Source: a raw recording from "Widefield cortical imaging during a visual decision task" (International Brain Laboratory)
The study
A head-fixed mouse turns a wheel to report the side of a grating while the dorsal cortex is filmed live by widefield calcium imaging. Mouse line, calcium indicator, scale and orientation are not recorded.

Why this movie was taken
It is one of many sessions from several mice, not chosen for what it shows, and may be uneventful. Left panel: fluorescence under 470 nm light. Right panel: change from the excerpt's mean (mid-grey none, white +6%, black -6%), not corrected for blood flow, so calcium and blood signals can mix. One contrast is used for the whole movie, set separately for each movie. It has 417 frames over 0 to 40.0 s, about 0.1 s apart. All gratings are listed as right. Onset, contrast and outcome: 0.6 s 100%, reward 1.4; 4.0 s 0%, error 5.3; 8.8 s 12.5%, reward 9.3; 12.2 s 0%, error 12.6; 16.5 s 6.25%, reward 17.1; 19.7 s 25%, reward 21.8; 24.5 s 100%, reward 25.9; 28.5 s 12.5%, error 29.1; 33.4 s 100%, reward 33.6; 36.4 s 12.5%, reward 37.5.

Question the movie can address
Does fluorescence across the dorsal cortex change during the excerpt, where and when, and is any change related to gratings or outcomes?

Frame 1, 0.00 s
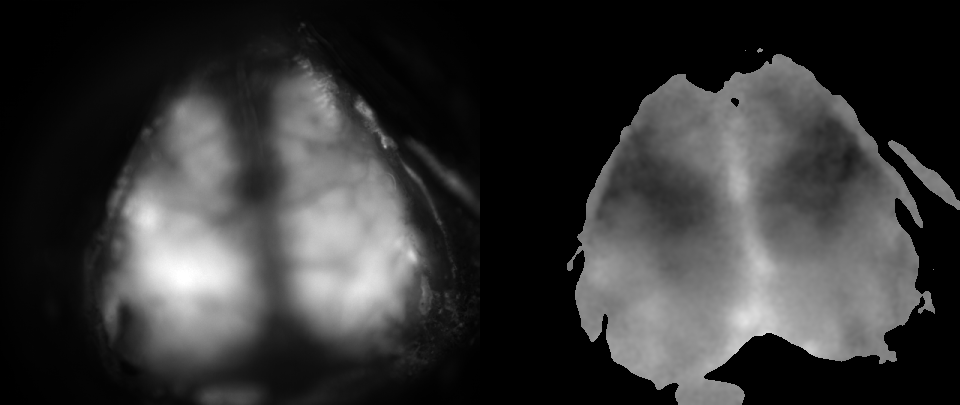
The dorsal cortex of an awake mouse is being imaged through the skull or a window, with the two hemispheres meeting at a dark midline where the sagittal sinus absorbs light. The tapering outline suggests that the frontal, motor areas lie at the narrow end and the visual areas at the broad end, with somatosensory cortex between and to the sides. When neurons fire, calcium enters and the indicator brightens, so each point pools the activity of many cell bodies and neurites. Active tissue also draws in blood over the next second or so, and haemoglobin absorbs the light, which can dim or distort that signal.

A right-side grating should first drive the left visual cortex, because the visual pathways cross. Wheel turning, licking and arousal usually engage much of both hemispheres, so the task probes how sensory and movement-related activity spread.

The first grating is still 0.6 s away. Both hemispheres are in a similar state: a broad frontal-to-lateral territory, probably motor and somatosensory, sits below its excerpt average, while posterior cortex is near average. This may be relatively quiet sensorimotor cortex between movements. The raised midline follows the sinus, so it more likely reflects blood volume or flow than neurons.

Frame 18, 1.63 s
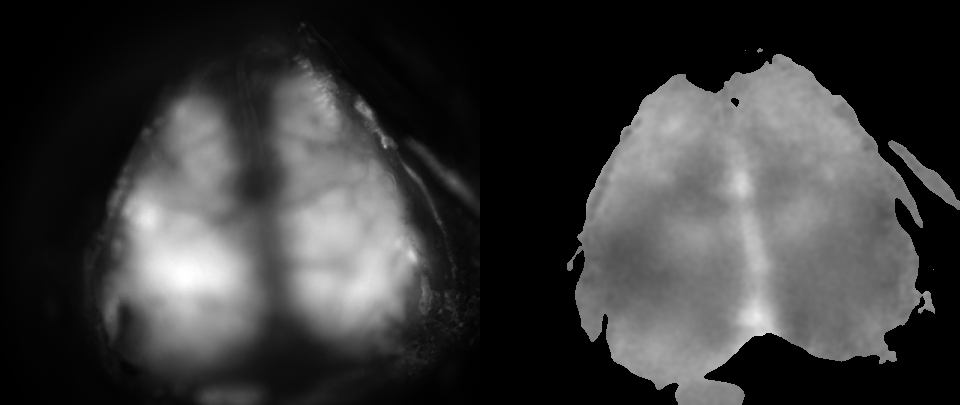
Paired sensorimotor territories in the two hemispheres come out of a shared low state. Their signal first falls further and contracts to a compact patch on each side, about 4% below average near 0.4 s, probably limb somatosensory and adjoining motor cortex. It then recovers, fastest after 1.0 s, and is slightly above average medially by 1.63 s, when frontal cortex is mildly raised and posterolateral cortex is slightly low. Recovery overlaps the 100% grating and the run-up to reward, so renewed firing with wheel movement or arousal could explain it. However, the outer parts were already recovering before onset, and fading blood absorption could contribute. No clear one-sided visual response stands out, despite the strong grating.

The midline flares about 0.25 s before reward, stays at the top of the contrast range for about 0.4 s and drops by 1.63 s, so reward did not start it. The sinus holds no neurons. In head-fixed mice, running brings an early loss of blood from the large midline veins (PMC11931294) and pushes the meninges toward the skull (PMC10942541). Either, during the wheel turn, could lighten the sinus, so the blood reading remains open.

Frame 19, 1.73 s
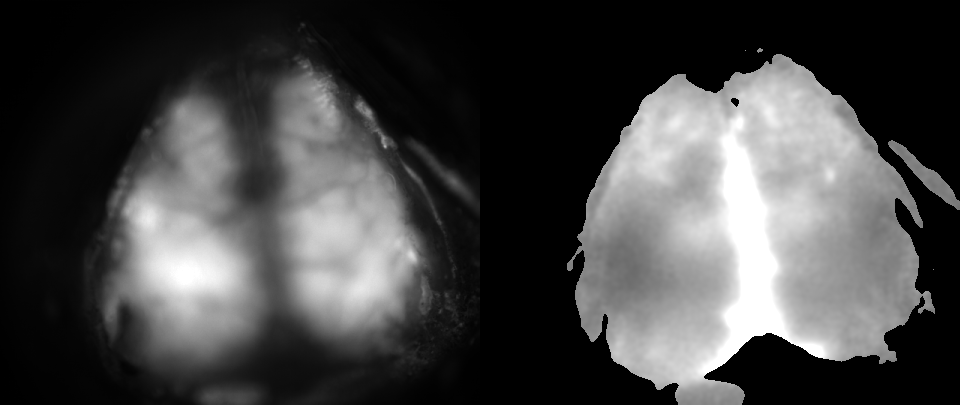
The cortex shows little that can be assigned safely to neurons in this step, 0.3 s after reward. Its underlying pattern persists: paired medial sensorimotor patches and frontal cortex stay higher than posterolateral cortex, on both sides. What changes is a sudden lift across both hemispheres within one 0.1 s frame, proportionally strongest by far over the midline sinus and the dim posterior margin, and weakest over posterolateral cortex. The medial patches gain about 3%, enough to hide a reward- or lick-related rise within the general lift.

A uniform addition of light does not explain the midline. The sinus is less than half as bright as the cortex beside it, yet it gains about one and a half times as much fluorescence in absolute terms, while tissue outside the brain hardly changes. Less absorption over the sinus fits better, either because blood is briefly squeezed out of it or because sinus and meninges shift toward the skull as the mouse moves. The brain does not slide measurably sideways, so any movement would be in depth. A one-frame jump is fast for blood leaving a vein, so displacement is perhaps likelier.

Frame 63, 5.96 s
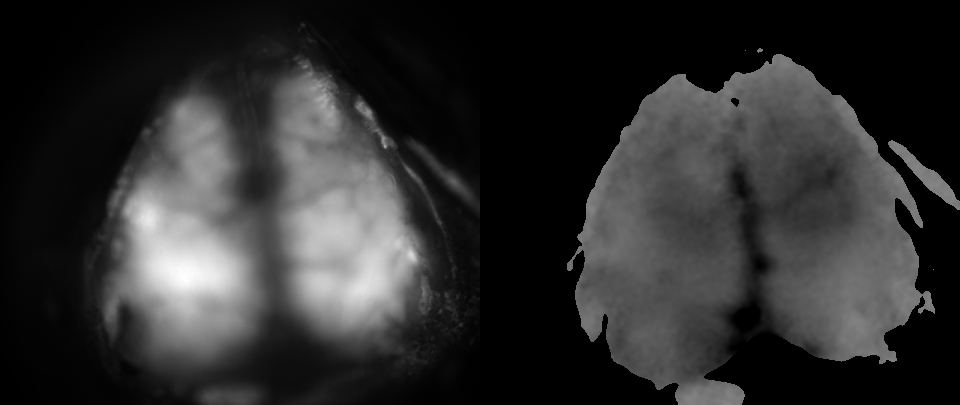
The sensorimotor territories of both hemispheres first become more active after the reward, then sink. Compact medial patches stand about 3 to 4% above average at 2.0 to 2.2 s, and remain when the midline has returned near average, so calcium from licking or limb movement is likely. They fade by about 2.5 s and are replaced by paired below-average patches at 3.17 and 3.85 s, probably a return to quieter firing, though delayed blood absorption could add to it. By 3.85 s lateral cortex is brighter, mainly in one hemisphere, before the next trial starts.

After the 0% trial begins, frontal and posterior cortex rise on both sides by 4.52 s. By 5.29 s the frontal rise has eased, leaving paired posterolateral foci, probably visual areas. With no grating contrast, and with the foci preceding the error, arousal, movement or expectation fits better than a visual or error response.

By 5.96 s, about 0.7 s after the error, both hemispheres dim, the midline and sensorimotor cortex most. The sinus and a fine vessel-like branch turn dark within about 0.1 s near 5.5 s and then stay dark. A sustained return of blood to the veins as movement stops is plausible alongside reduced firing, but so abrupt an onset also suggests that the tissue settles back in depth.

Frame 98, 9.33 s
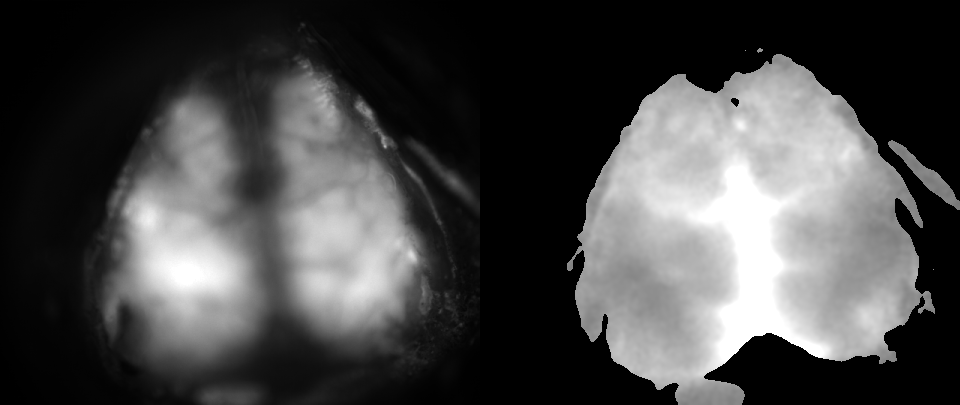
The sensorimotor territories return to a low state before the next grating, then climb during the trial before reward arrives. After the error, small medial frontal patches rise on both sides by 7.12 s, while paired posterolateral foci, probably visual cortex, dip by 4 to 5%. By 8.17 s this has reversed: posterior cortex is higher and sensorimotor cortex darkens to about 5% below average. Similar lows preceded the first two trials. In the standard task the mouse must hold the wheel still for 0.4 to 0.7 s before each grating (PMC8137147), so reduced movement-related firing is a reasonable guess, with blood absorption possibly adding to it.

Sensorimotor cortex climbs from about 2% below average at the 12.5% grating to average or just above by 9.04 s, while the midline is still dark, and to about 2% above by 9.23 s. This precedes reward and fits firing around the wheel turn; in a similar wheel task, activity spread over both hemispheres before movement (PMC8324299).

At 9.33 s, about when reward is delivered, the midline flare returns. The sinus again gains more fluorescence than the brighter cortex beside it, so a loss of absorption there, from moved blood or tissue, fits. It would mask a modest reward response, and no one-sided visual response to the grating can be distinguished.

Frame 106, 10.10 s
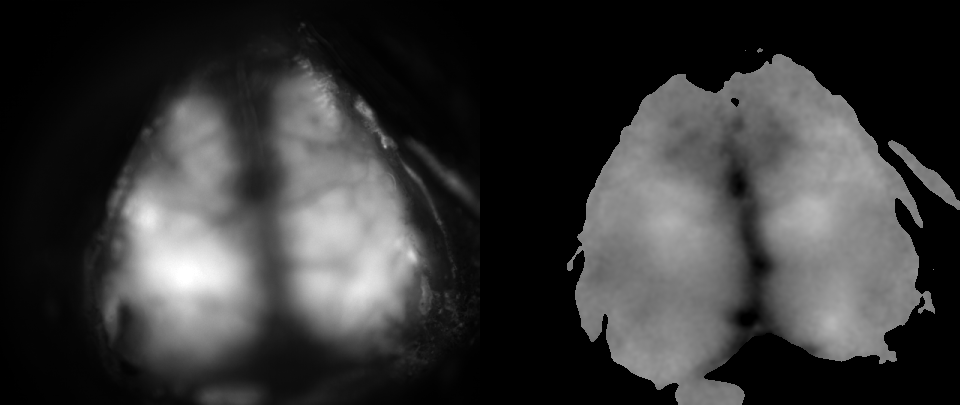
Sensorimotor cortex becomes more active on both sides after the reward, but the hemispheres are out of step. A broad rise already present at 9.42 s tightens by 9.62 s into a focus in one hemisphere, probably limb somatosensory and adjoining motor cortex. The matching area opposite is clearly raised by 10.00 s, as the first weakens; by 10.10 s the pair is modest and nearly even. Because the focus outlasts the midline flicker, calcium entry during firing is plausible, perhaps from limb movement or licking, though blood absorption still mixes in. Medial frontal cortex meanwhile stays low relative to these areas, so this is not a uniform arousal rise.

The midline flare vanishes, returns at 9.71 s, vanishes again, then becomes a deep trough between 10.00 and 10.10 s. The second flare, about 0.4 s after reward, shows that reward delivery alone does not set its timing. Repeated small displacements of the sinus or meninges, as a moving or licking mouse might produce, fit such rapid flicker better than a change in the volume of blood.

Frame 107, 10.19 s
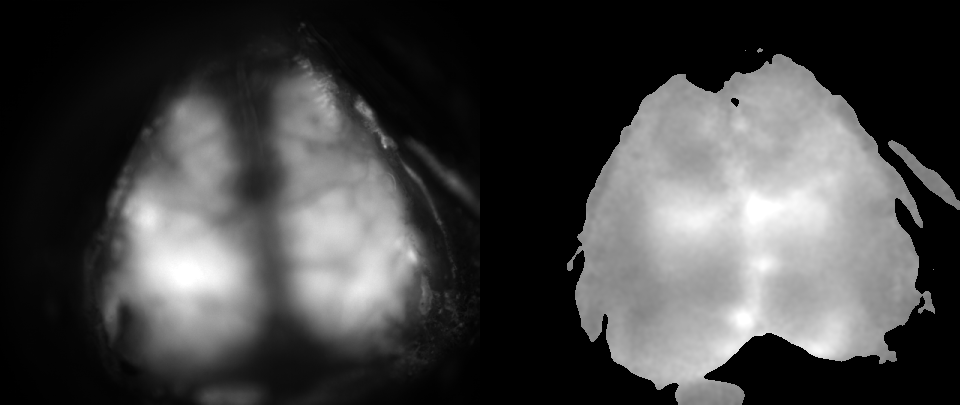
Sensorimotor cortex probably fires more strongly on both sides, about 0.9 s after reward. The paired patches that were modest at 10.10 s brighten into a broad band across the two hemispheres, while posterolateral cortex changes little and medial frontal cortex, though lifted, stays lower. Calcium entry can raise fluorescence this quickly, and probable limb somatosensory and motor areas would fit a movement such as licking or a postural adjustment, but no behaviour is visible here. The two-sided pattern does not resemble a response to a right-side grating.

The midline reverses from trough to flare within the same frame, and two posterior spots along the sinus that were darkest become among the brightest. Such a reversal is too fast for an ordinary change in blood volume and favours a small displacement of the sinus and meninges. That probably inflates the overall lift and the bright medial edge of one hemisphere. It explains the lateral parts of the patches less well, because they lie away from the sinus. With only one frame, a sustained neural rise remains unproven.

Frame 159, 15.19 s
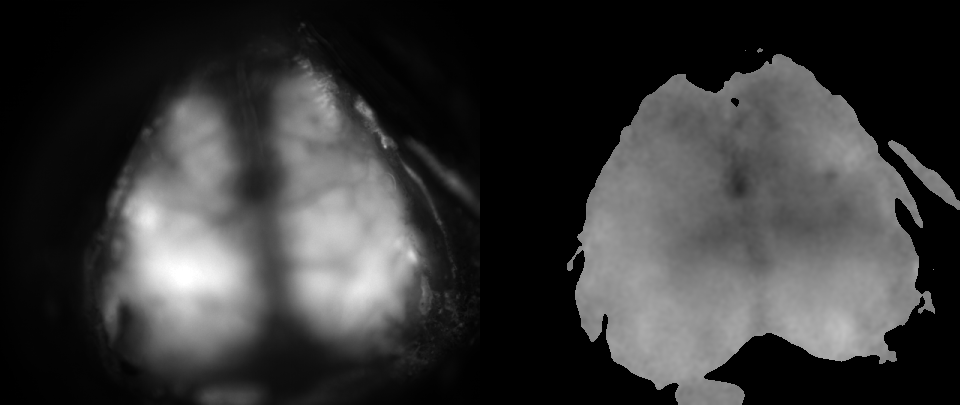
Sensorimotor cortex stays active on both sides after the reward, then falls quiet before the next trial. Its paired patches are 5 to 6% above average at 10.4 to 10.8 s and still raised at 11.06 s although the midline flare has largely faded, so the rise lasted and probably includes calcium. By 11.83 s the same areas and adjoining frontolateral cortex are deeply low, about 0.4 s before trial onset, repeating the earlier pre-trial lows and fitting reduced movement, with blood absorption possibly adding.

At 12.69 s the midline flares just after an error, so reward delivery cannot be its only trigger; movement around the response would serve after either outcome. A frontolateral rise of 2 to 3% on both sides outlasts it, persisting when the midline is dark at 12.88 s and until about 13.1 s. It probably includes calcium from movement, but is weaker and shorter than the last post-reward rise.

Posterior cortex then rises, more in one hemisphere, at about 13.65 s. Paired posterolateral areas, probably visual cortex, dip by 4 to 5% near 14.4 s and recover above average by 15.19 s, while medial sensorimotor cortex sinks. A similar dip and reversal followed the first error. With no grating contrast in either trial, a shift in arousal or blood flow fits better than loss of a visual stimulus.

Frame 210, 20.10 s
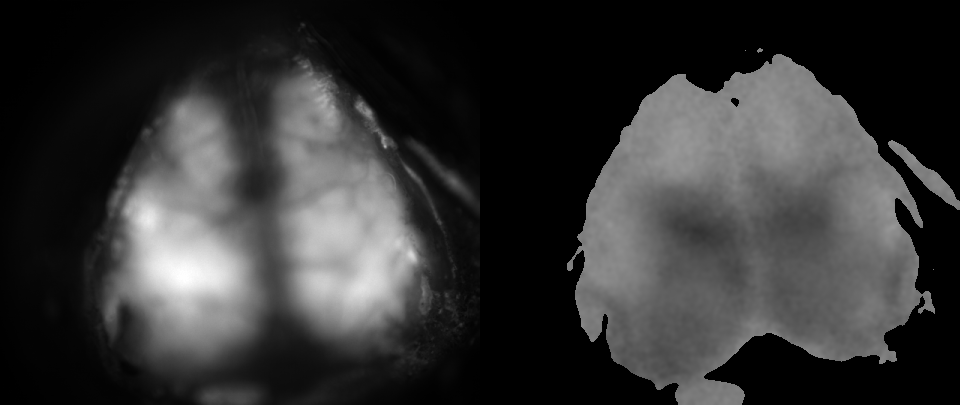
Sensorimotor cortex again becomes active on both sides after a reward, then falls quiet before the next trial. Near or slightly below average at 16.83 s, just after the 6.25% grating, it reaches about 6% above average by 17.50 s, 0.4 s after reward, and its paired bright patches persist at 17.69 and 18.46 s. The midline is dark at 17.69 s while the patches remain, so the midline flare cannot explain them; this strengthens the case for calcium, perhaps from licking or limb movement.

By 19.23 s the same areas and frontolateral cortex are deeply low, as before most earlier trials. Less movement is a likely cause, though blood drawn in by the preceding activity could deepen the fall. The pre-trial low is not invariable: at 15.96 s frontolateral cortex was raised while posterolateral cortex dipped, on both sides but unequally.

A posterior focus, probably visual cortex, rises mainly in one hemisphere to about 3% at 16.44 to 16.54 s, but it begins before the grating appears at 16.5 s and fades by 16.9 s, so it is not a grating response. At 20.10 s, 0.4 s into the 25% grating, frontal cortex has recovered while the medial patches stay low. Posterior cortex is mildly low on both sides, with no clear one-sided visual response.

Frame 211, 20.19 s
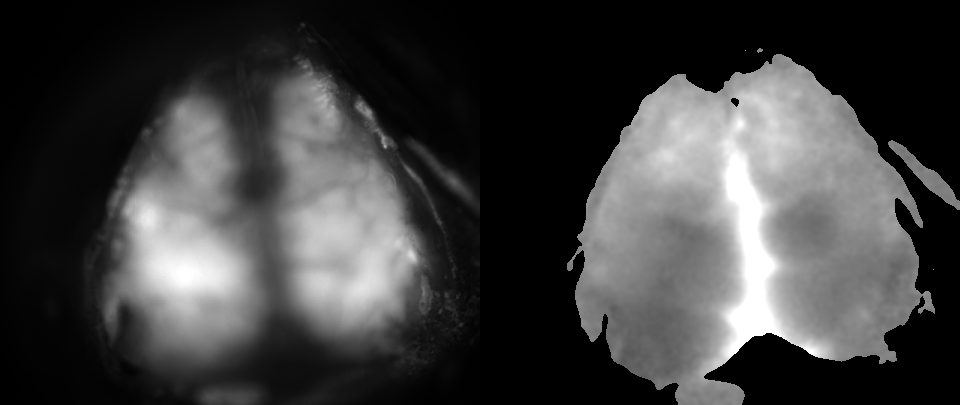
The cortex may be starting to recover from its pre-trial low, about 0.5 s after the 25% grating, but little of this frame's rise can be assigned to neurons. The medial sensorimotor patches climb from clearly below average to near or slightly below it within 0.1 s, more in one hemisphere than the other, and frontal cortex brightens with a small focus on the same side. Renewed firing with wheel movement would fit, and calcium can rise this quickly. However, the midline and dim posterior margin flare at once, so the same artefact probably inflates the frontal and medial rise. Posterior cortex changes less, and no one-sided visual response stands out.

This flare comes 1.6 s before reward, so neither reward nor error is needed to trigger it; movement during the trial is the likelier common factor. The sinus again gains about twice the fluorescence of the cortex beside it, which points to displaced tissue or blood rather than extra light. Later frames must show whether the sensorimotor recovery outlasts it.

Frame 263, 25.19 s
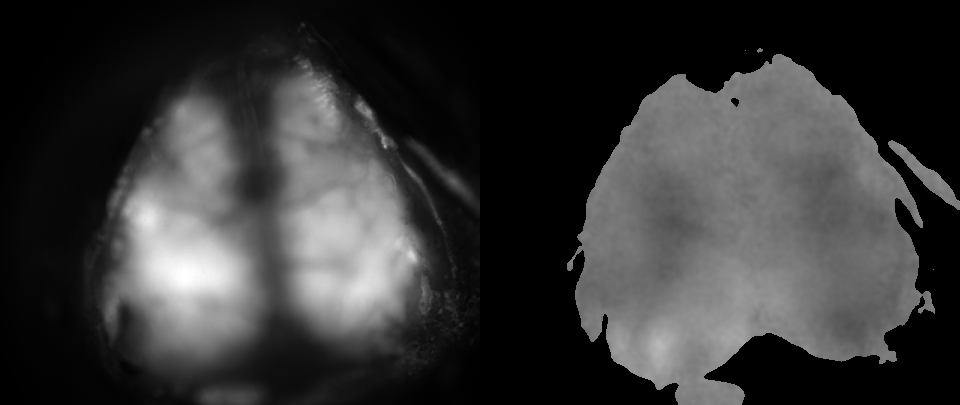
The sensorimotor cortex did begin a real recovery, though brief: with frontal cortex it peaks near 20.6 s, partly under the flare, and its medial patches are still about 1% above average near 21.0 s, after the flare has mostly faded. By 22.69 s, 0.9 s after reward, they form a strong bright pair flanking a weaker midline, repeating the earlier post-reward rises and probably reflecting calcium during licking or limb movement. Frontolateral cortex then dims unevenly by 23.56 s, and the medial areas fall about 4% below average by 24.0 to 24.33 s, just before the next grating. Reduced movement and delayed blood absorption could both contribute. They have only partly recovered at 25.19 s.

A posterior focus, probably visual cortex, now rises mainly in one hemisphere, opposite the one raised at 16.5 s. It grows from about 20.9 s to about 5% at 21.6 to 21.7 s, collapses within 0.4 s of reward, and returns weakly from 24.9 s in the 100% trial. A crossed visual response would have to stay in one hemisphere, because every grating is on the right, so the two foci cannot both be one; which hemisphere is left is not established. Its absence about 0.5 s after the 25% grating argues against a simple onset response; grating motion as the wheel turns, or arousal, may contribute.

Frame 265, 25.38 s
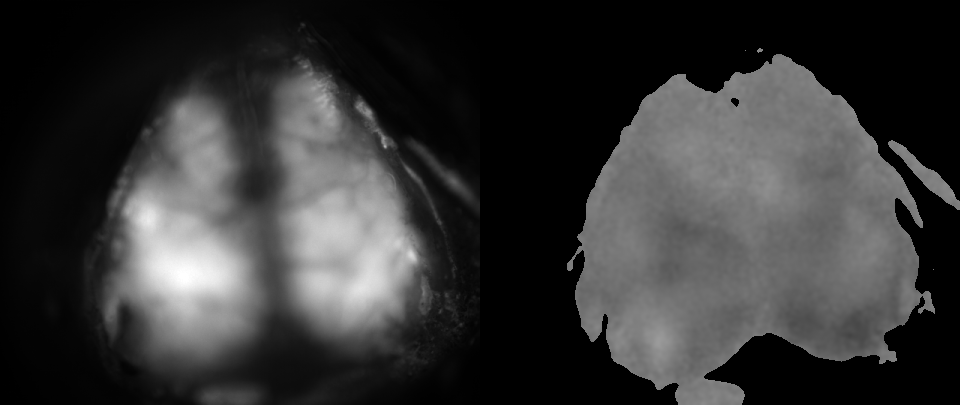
The posterior focus, probably visual cortex, stays active on one side through 0.7 to 0.9 s of the 100% grating. It is slightly clearer at 25.29 s and weaker but still distinct at 25.38 s, while the matching cortex opposite remains below average. Because the focus survives as the cortex and midline around it dim, it is not part of a general change across the brain. Sustained calcium from a visual response is plausible, with the grating's motion under the wheel possibly contributing, but the hemisphere's identity is still unknown.

Sensorimotor cortex is still recovering: the low patches at 25.19 s become shallower on both sides, and medial frontal cortex rises slightly, about 0.5 s before reward. Wheel movement or preparation for it could drive this, though the changes are small. Posterior medial cortex, including the midline, loses its mild elevation mainly in the last 0.1 s. A drop that fast and that close to the sinus is probably partly the midline artefact, so I would not read it as neural suppression.

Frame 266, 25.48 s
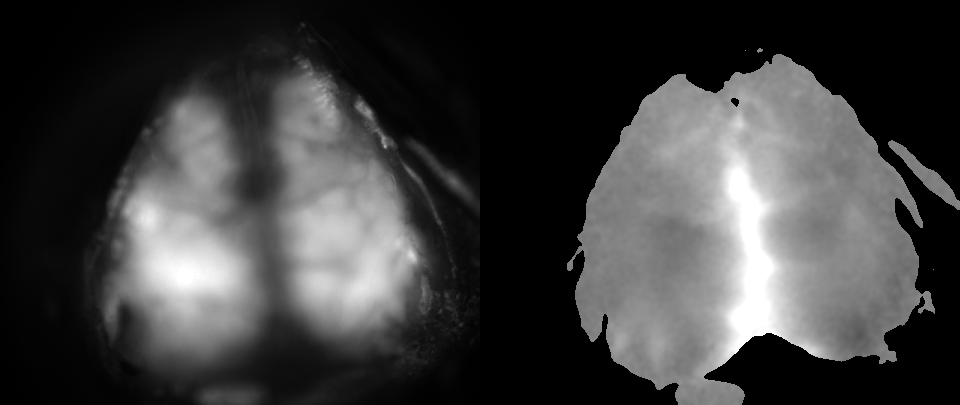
The cortex gives little new neural signal here, about 1 s into the 100% grating and 0.4 s before reward. The midline over the sinus goes from near average to far above it in one 0.1 s step, and the dim posterior margin rises with it, while lateral cortex changes little. The sinus holds no neurons, and blood volume should not shift that fast, so a displacement of the sinus and meninges as the mouse moves again fits best. Like the flare at 20.19 s, this one precedes reward, so reward delivery is not needed; movement during the choice could be responsible. The slight midline dimming just before it was probably part of the same fluctuation.

Beneath the flare, the paired sensorimotor patches are back near average but still lower than their surroundings. Their recovery is uncertain because the flare lifts them too, and the mild medial frontal rise may be contaminated in the same way. The posterior focus, probably visual cortex, is now fainter against its surroundings on its one side. Calcium there may be declining, but one frame cannot establish that the response is ending.

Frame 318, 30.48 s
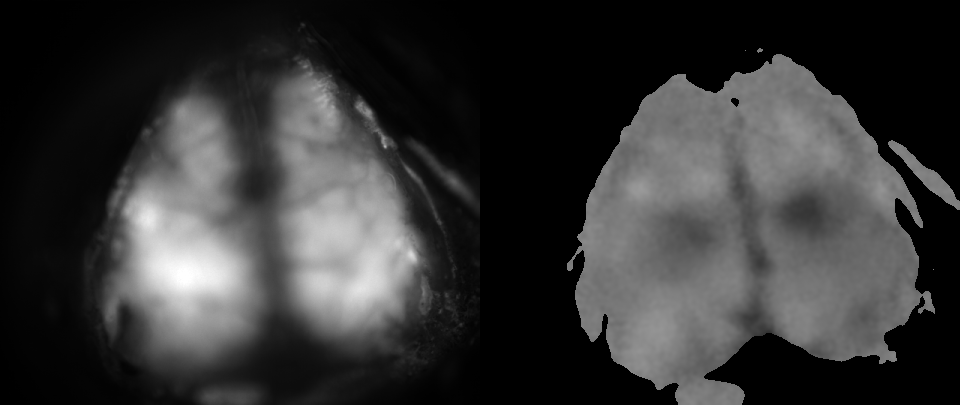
Sensorimotor cortex again goes through a post-reward rise and a pre-trial low. A frontolateral focus in one hemisphere, probably motor or orofacial and forelimb cortex, is already growing as reward is delivered. By 26.35 to 26.5 s it is joined by medial patches on both sides, each about 5% above average. The midline flare inflates them, but patches and focus outlast most of it at 26.9 s and a weaker elevation remains on the focus side at 27.12 s, so calcium during licking or limb movement is likely. By 27.98 s, frontolateral bands are low on both sides, 0.5 s before the next grating, consistent with less movement and perhaps delayed blood absorption.

The posterior focus, probably visual cortex, does not end with the choice: on the same side as before, it is raised from 25.8 s and strongest, nearly 4%, at about 27.2 s, 1.3 s after reward, when the flare has gone.

At 28.85 s, 0.35 s into the 12.5% grating, medial frontal cortex is slightly raised and no one-sided posterior response is evident. After the error, the frontolateral focus returns weakly at 29.62 s on the same side, beside a dark midline, while posterolateral cortex opposite dips, then recovers. By 30.48 s, compact medial sensorimotor patches are low on both sides. This is almost 3 s before the next trial, so such lows are not tied to imminent onset; probably they mark quiet periods generally.

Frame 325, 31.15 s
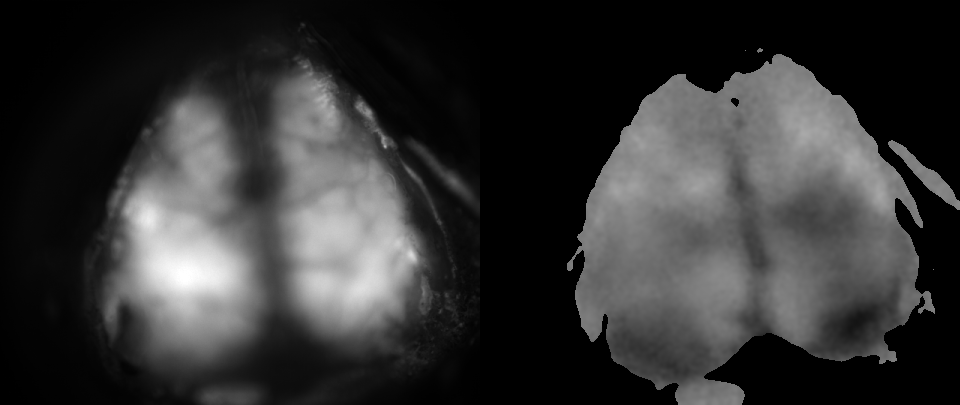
Posterolateral cortex, probably visual areas, loses signal on both sides while sensorimotor cortex starts to leave its quiet state. The posterior dip emerges by about 30.7 s, is deepest near 31.0 s and much stronger in one hemisphere, and has eased only slightly by 31.15 s. The midline is already lightening as the dip deepens, so fluctuating light is a poor explanation. Less firing is plausible, perhaps from an arousal change or eye movement, with blood absorption adding to it.

Similar posterior dips came about 1.7 to 1.8 s after the two 0% errors, and this one peaks about 1.9 s after a 12.5% error. A post-error change of state is therefore possible, but three cases are few, and a dip also appeared at 15.96 s, well after an error.

The paired sensorimotor patches deepen until about 30.8 s, then recover unevenly, lagging on the side of the stronger posterior dip. Frontolateral cortex rises on both sides by 31.15 s, perhaps as movement resumes.

